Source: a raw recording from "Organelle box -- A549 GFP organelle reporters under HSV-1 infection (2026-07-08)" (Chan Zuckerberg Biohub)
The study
Live A549 human lung adenocarcinoma cells, each well carrying one GFP-tagged organelle marker, are filmed uninfected or after adding mCherry-tagged herpes simplex virus 1 (HSV-1) at MOI 3, on a spinning-disk confocal.

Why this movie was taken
It is one of 32 infected fields with this marker (wells B1, C1), collected alongside 18 uninfected fields (wells A1, D1) for comparison; it was not chosen for what it shows and may be uneventful. This field is from well C1. Top left: GFP-SEC61B, an endoplasmic reticulum marker, as a maximum projection that may not span the whole cell depth. Top right: label-free phase reconstructed from brightfield, one plane. Bottom left: the virus's mCherry, which reports infected cells, one plane. Bottom right: Hoechst (DNA), one plane. Seven frames, at 0, 3, 6, 9, 12, 15 and 18 h after virus addition; 0.351 µm per pixel. Fluorescence is reduced in size, with fixed contrast and gamma 0.7; the brightest parts can saturate. Bleaching, drift and focus are uncorrected. Cells can move, divide or detach unseen between frames, and fields of one well may overlap.

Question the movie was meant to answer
Do the ER marker, cell shape, viral mCherry signal and nuclear DNA stain change over 18 h after virus addition, and if so when and in which cells?

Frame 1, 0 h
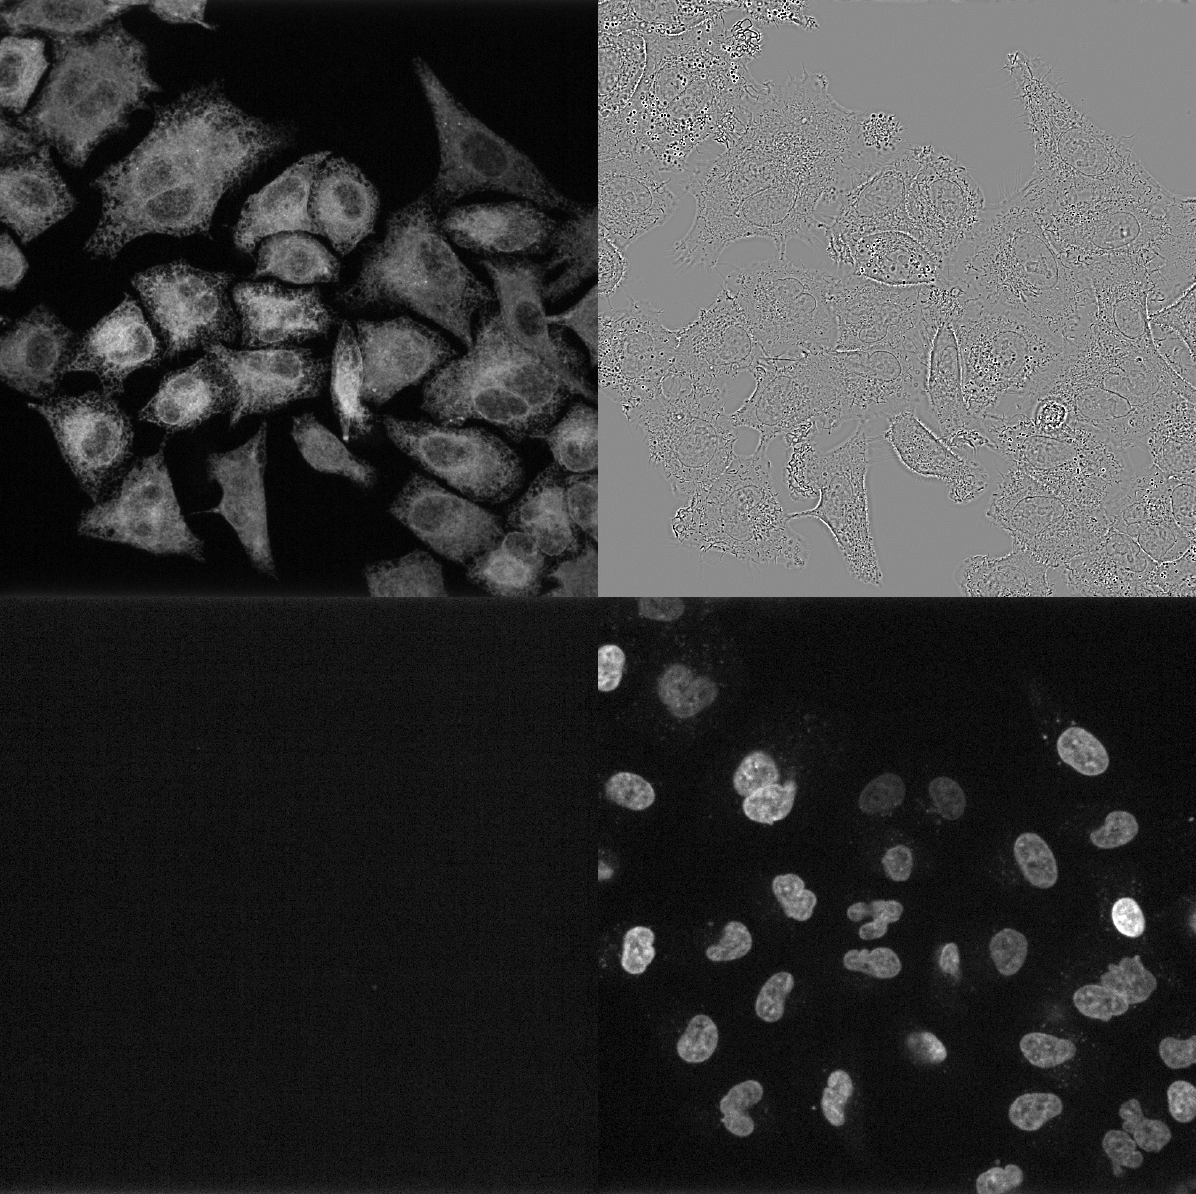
These A549 lung carcinoma cells are spread in loose epithelial islands, and each carries GFP on SEC61B, a subunit of the translocon through which new secretory and membrane proteins enter the ER. The marker traces a healthy ER: a bright nuclear envelope rim, dense sheets around the nucleus, and a lacy tubular network thinning toward the cell margins. Brightness differs between neighbours, probably through unequal expression and cell thickness.

Hoechst shows interphase nuclei with mottled chromatin and no clear mitotic figures. Several are lobed or paired within one cell, variation that precedes any viral effect. In phase, most cells are flat and well attached, with a few narrower, thicker or granular ones.

HSV-1 delivers its genome into the nucleus, where it transcribes, replicates and packages DNA. From other work, replication compartments push host chromatin aside, viral glycoproteins are made at the ER, and capsids leave across the nuclear envelope, which is continuous with it. The experiment therefore asks whether ER, nucleus and cell shape change together. At MOI 3, random delivery would leave about 5% of cells without an infectious particle. No cell yet shows mCherry above background, as expected before viral gene expression, so this frame serves as the baseline.

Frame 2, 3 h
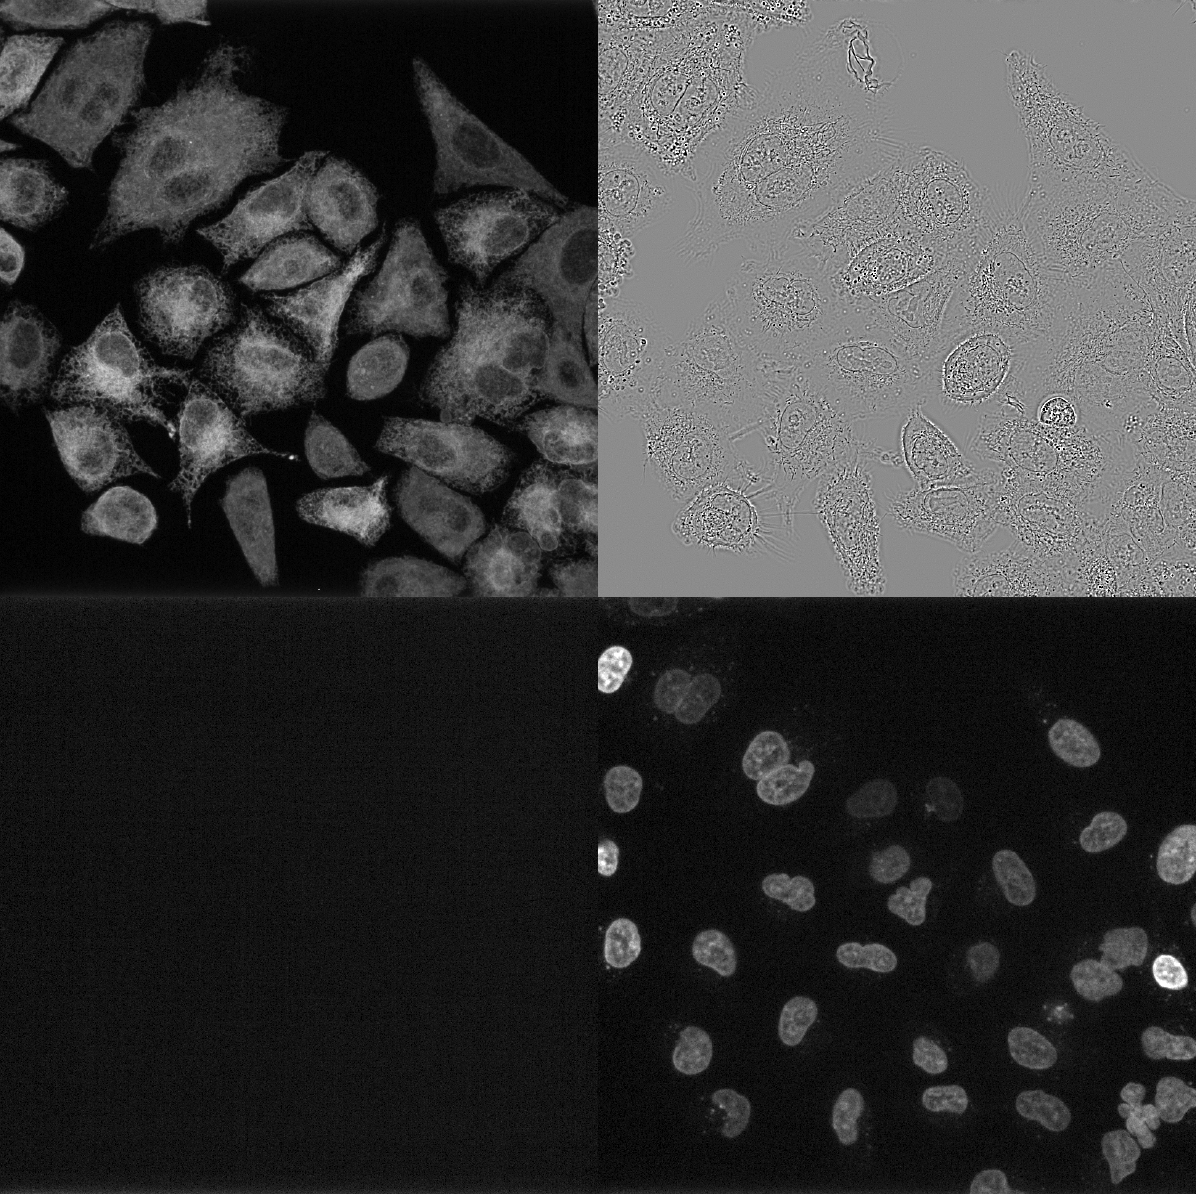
At 3 h the cells are still remodelling their shape and position, while viral expression remains below detection: no cell shows mCherry above background. From other work, HSV-1 genomes can already be in nuclei and transcribing immediate-early genes by now, so the absence of signal does not mean the cells are uninfected; the reporter may simply need more protein to accumulate.

Two previously spread cells have pulled in. The triangular cell at the lower edge of the island is now a compact oval, with fine retraction fibres still anchored where its margin had been, and a cell in the island's centre has become a thick, sharp-edged ellipse. Their ER looks denser and smoother, probably because the network is packed into less area. Neighbours instead extend ER-filled processes, consistent with ordinary A549 motility. Rounding could be early cytopathic effect, pre-mitotic rounding or routine retraction; neither nucleus shows condensed chromosomes.

Elsewhere the reticular ER, nuclear rims and mottled chromatin persist, with no clear exclusion of host DNA.

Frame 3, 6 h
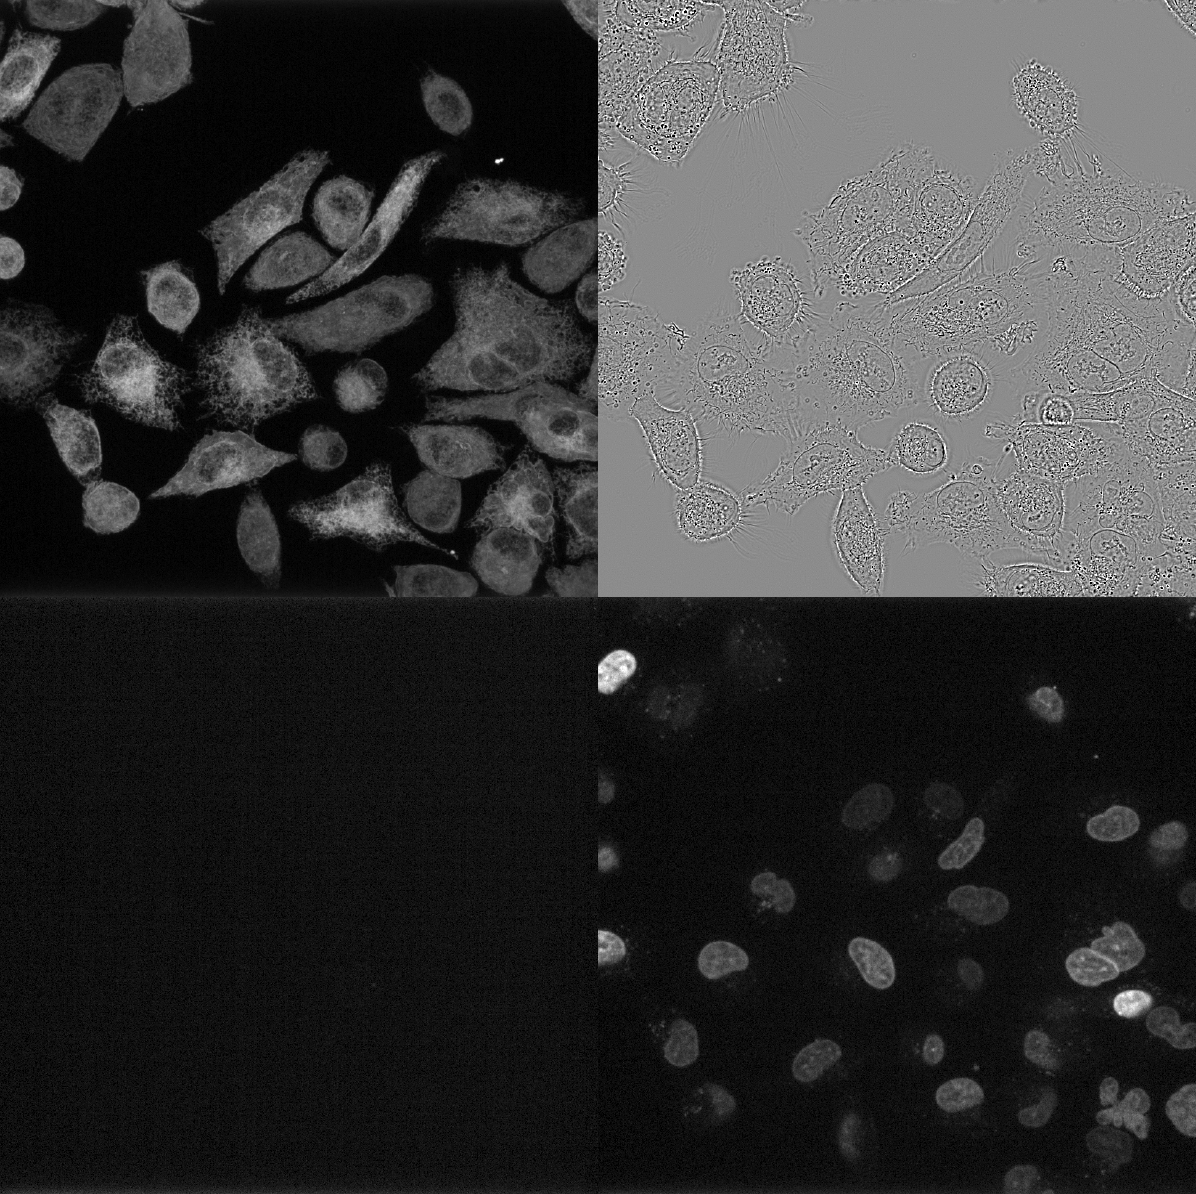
Cell retraction now spreads through the field, while viral mCherry remains undetected. The ER-filled area falls by about a fifth since 3 h. Fields infected in parallel also shrink, whereas uninfected fields keep spreading over the same hours, so this retraction is probably a response to virus or inoculum rather than routine motility, though it cannot be assigned cell by cell. The centre cell that had pulled in by 3 h is now nearly spherical, as is the small angular cell below it. The long triangular cell at the island's upper edge has collapsed to a small oval trailing retraction fibres, the huge lacy binucleate cell has drawn up leaving long fibres where it lay, and a spread cell on the left has become compact. These cells are probably losing adhesions or contracting their actin cortex.

The centre cell's persistent rounding around an intact nucleus, without condensed chromosomes, weakens the pre-mitotic explanation. Its ER is packed around an off-centre nucleus, whereas still-flat neighbours keep reticular networks, so ER compaction appears to follow shape.

Hoechst edges are no sharper than in uninfected nuclei, so chromatin displacement is not yet evident; dim nuclei in thickened cells may simply lie outside the single plane.

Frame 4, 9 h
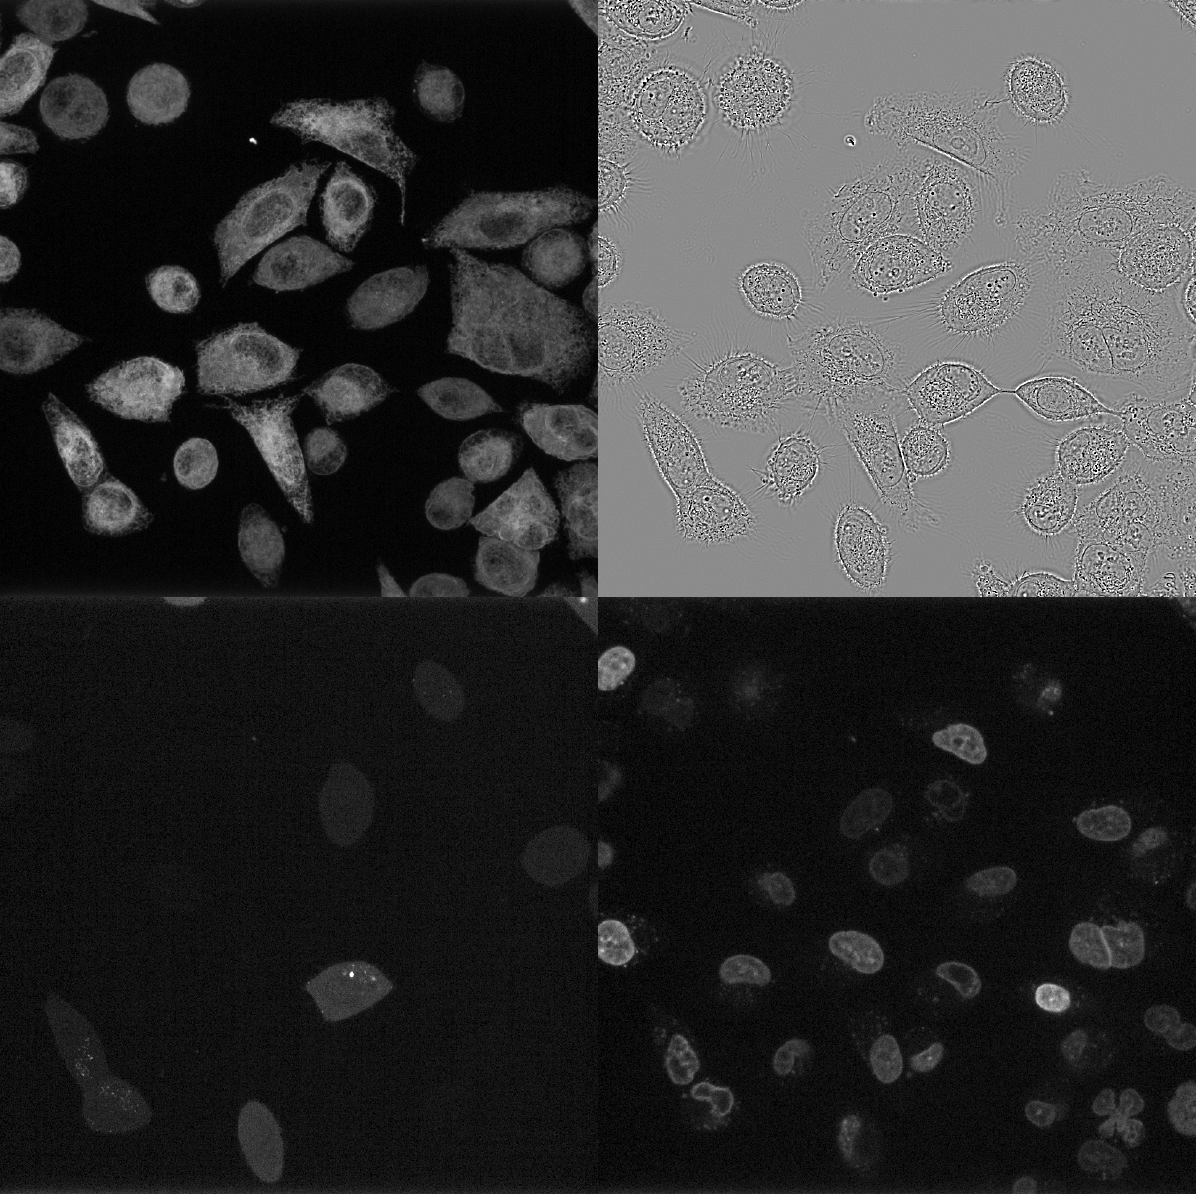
Viral gene expression has crossed the detection threshold in a minority of cells: mCherry first appears between 6 and 9 h, diffuse at unequal levels. The brightest cell, in the island's centre, and the joined pair at the lower left also hold puncta, possibly assembling virus or reporter aggregates. Unequal levels probably reflect different genome doses or start times.

Infected nuclei are reorganizing. In the central cell, one of the pair and the small cell in the upper cluster, Hoechst forms a rim around a dim interior, roughly three times brighter than the interior in the two clearest, whereas uninfected nuclei are nearly even. This fits replication compartments displacing host chromatin (PMC6832731), although viral DNA is not labelled. The slender lower cell, second brightest in mCherry, has no such rim yet, so the two changes need not coincide. No mCherry-negative nucleus has an equally strong rim.

Retraction continues across the field while uninfected fields still spread, yet in single cells it does not match the reporter: two large cells beyond the island and several small ones are round without clear mCherry, while the central cell, apparently the one round at 6 h, has re-spread. Rounding is therefore reversible in individual cells. Two lacy, mCherry-negative cells have also compacted their ER as they pulled in.

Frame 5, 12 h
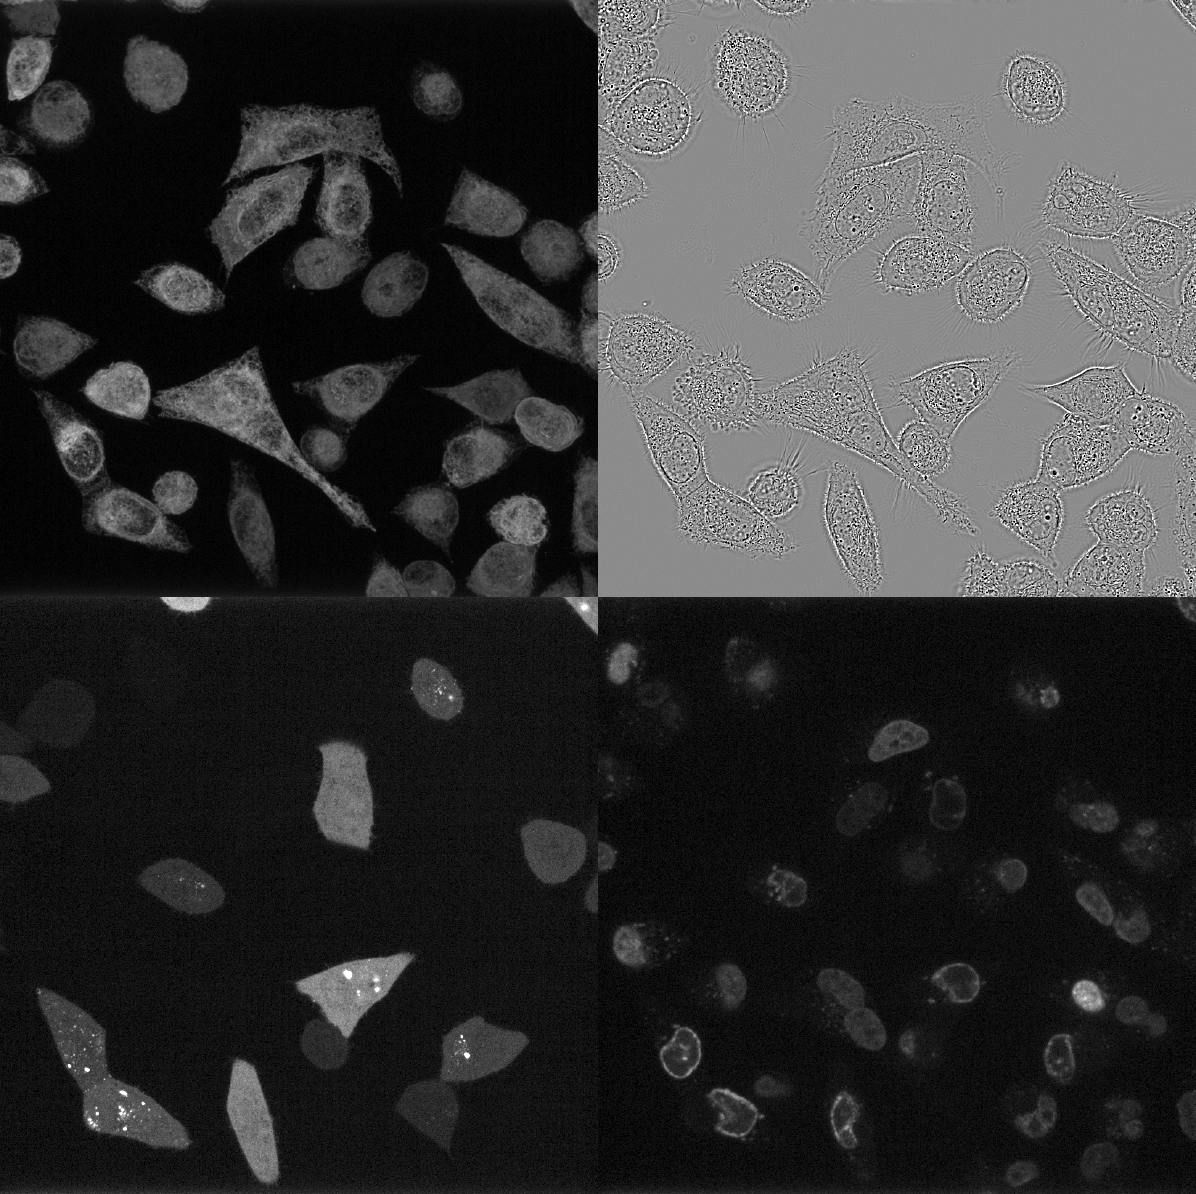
Viral expression is now accelerating and reaching more cells: those lit at 9 h have brightened, and mCherry now marks about 16% of the field against 6% at 9 h. The formerly round cell left of centre, barely above background at 9 h, is now clearly positive, and the small round cell below the central one and a large round cell beyond the island light up for the first time. These two had rounded before any reporter appeared, so retraction can precede detectable expression. Late onsets could reflect lower genome dose, slower starts or secondary spread.

Host chromatin is further displaced. Sharp Hoechst rims surround dim interiors in the central cell, the joined pair (whose nuclei look larger), the slender lower cell and a newly positive cell on the right, strengthening the replication-compartment interpretation.

Puncta grow over or beside nuclei, probably viral assemblies or aggregates, yet two brightly diffuse cells lack them, so reporter level alone does not explain them.

Several positive cells have elongated rather than rounded, while the mCherry-negative binucleate cell has narrowed. ER stays reticular around infected nuclei, without evident fragmentation. Two negative central cells now share one ER outline, through overlap or possibly fusion; their nuclei have no rims.

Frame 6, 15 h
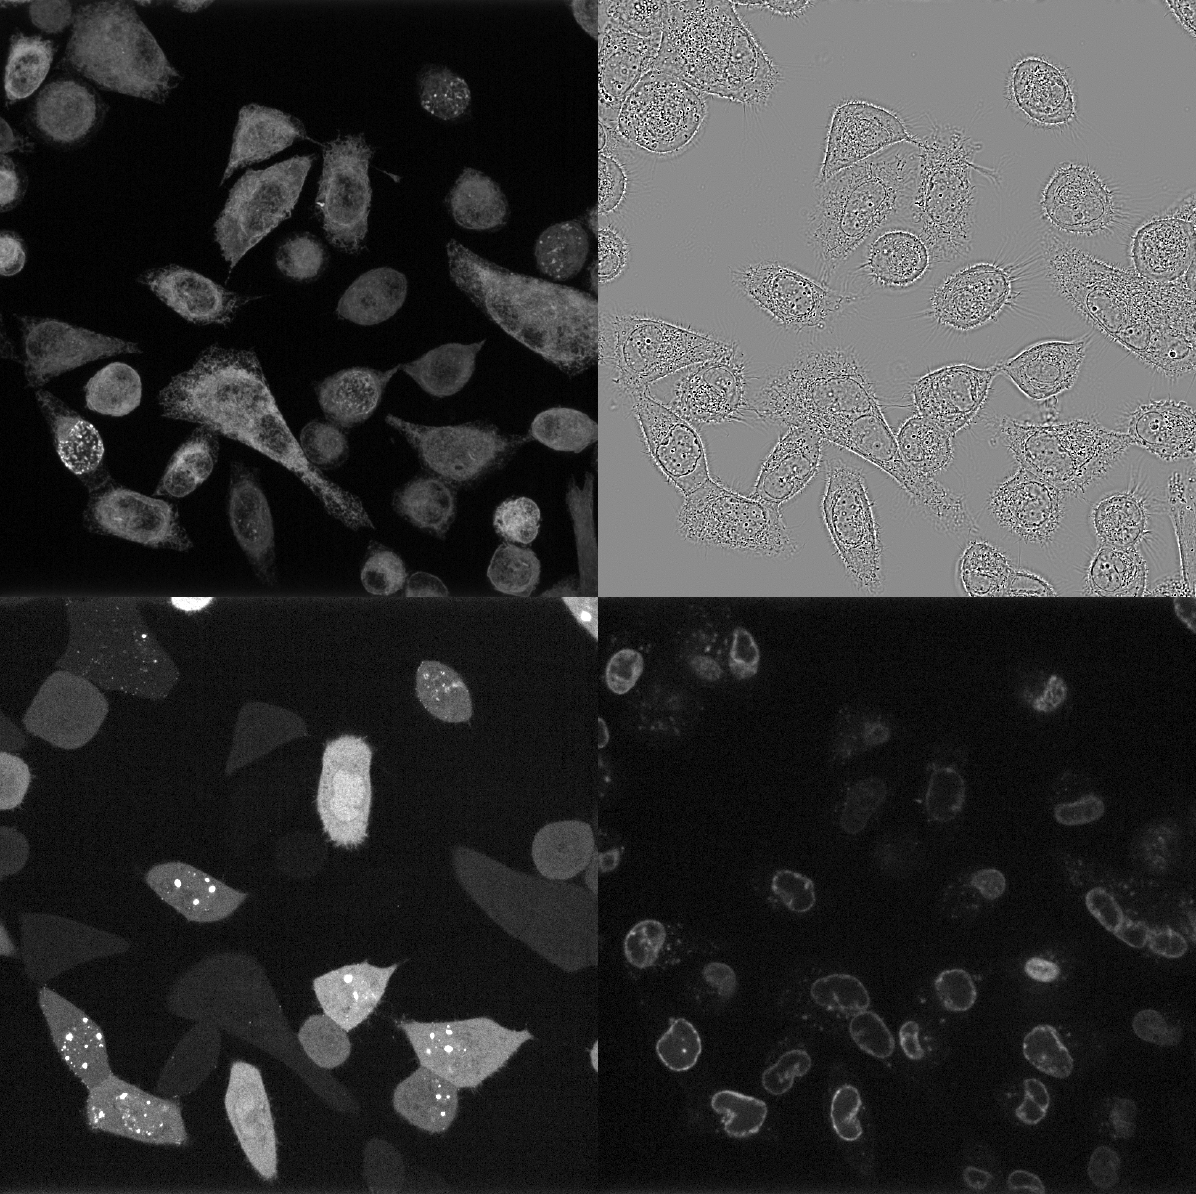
Infection is now reaching most of the field. Several 12 h negative cells have crossed mCherry detection, including the retracted top cell of the upper cluster, the elongated multinucleate cell on the right and the central two-nucleus cell. The last is evenly faint across its length, favouring shared cytoplasm, though overlap remains possible. Its nuclei, evenly stained at 12 h, now have strong Hoechst rims, and moderate rims appear in two cells whose mCherry is still at background, so chromatin displacement need not await strong reporter expression.

In the left oval cell and the upper cell of the joined pair, small puncta give way to fewer, larger bodies, suggesting growth or coalescence. The brightest upper-cluster cell now concentrates mCherry in its nucleus, so reporter distribution also changes.

The ER marker shows its clearest change yet: SEC61B gathers into bright spots over the nuclei of that joined-pair cell and the bright central cell, in two rounder positive cells, and sparsely in the slender cell. These could be nuclear-envelope folds or ER aggregates. The right-hand round cell has no mCherry bodies, and elsewhere spots and bodies do not coincide, so fluorescence crossover is unlikely. Uninfected interphase nuclei lack such spots. Other positive cells stay reticular, while the small round cell beside the pair has re-spread, turning faintly positive.

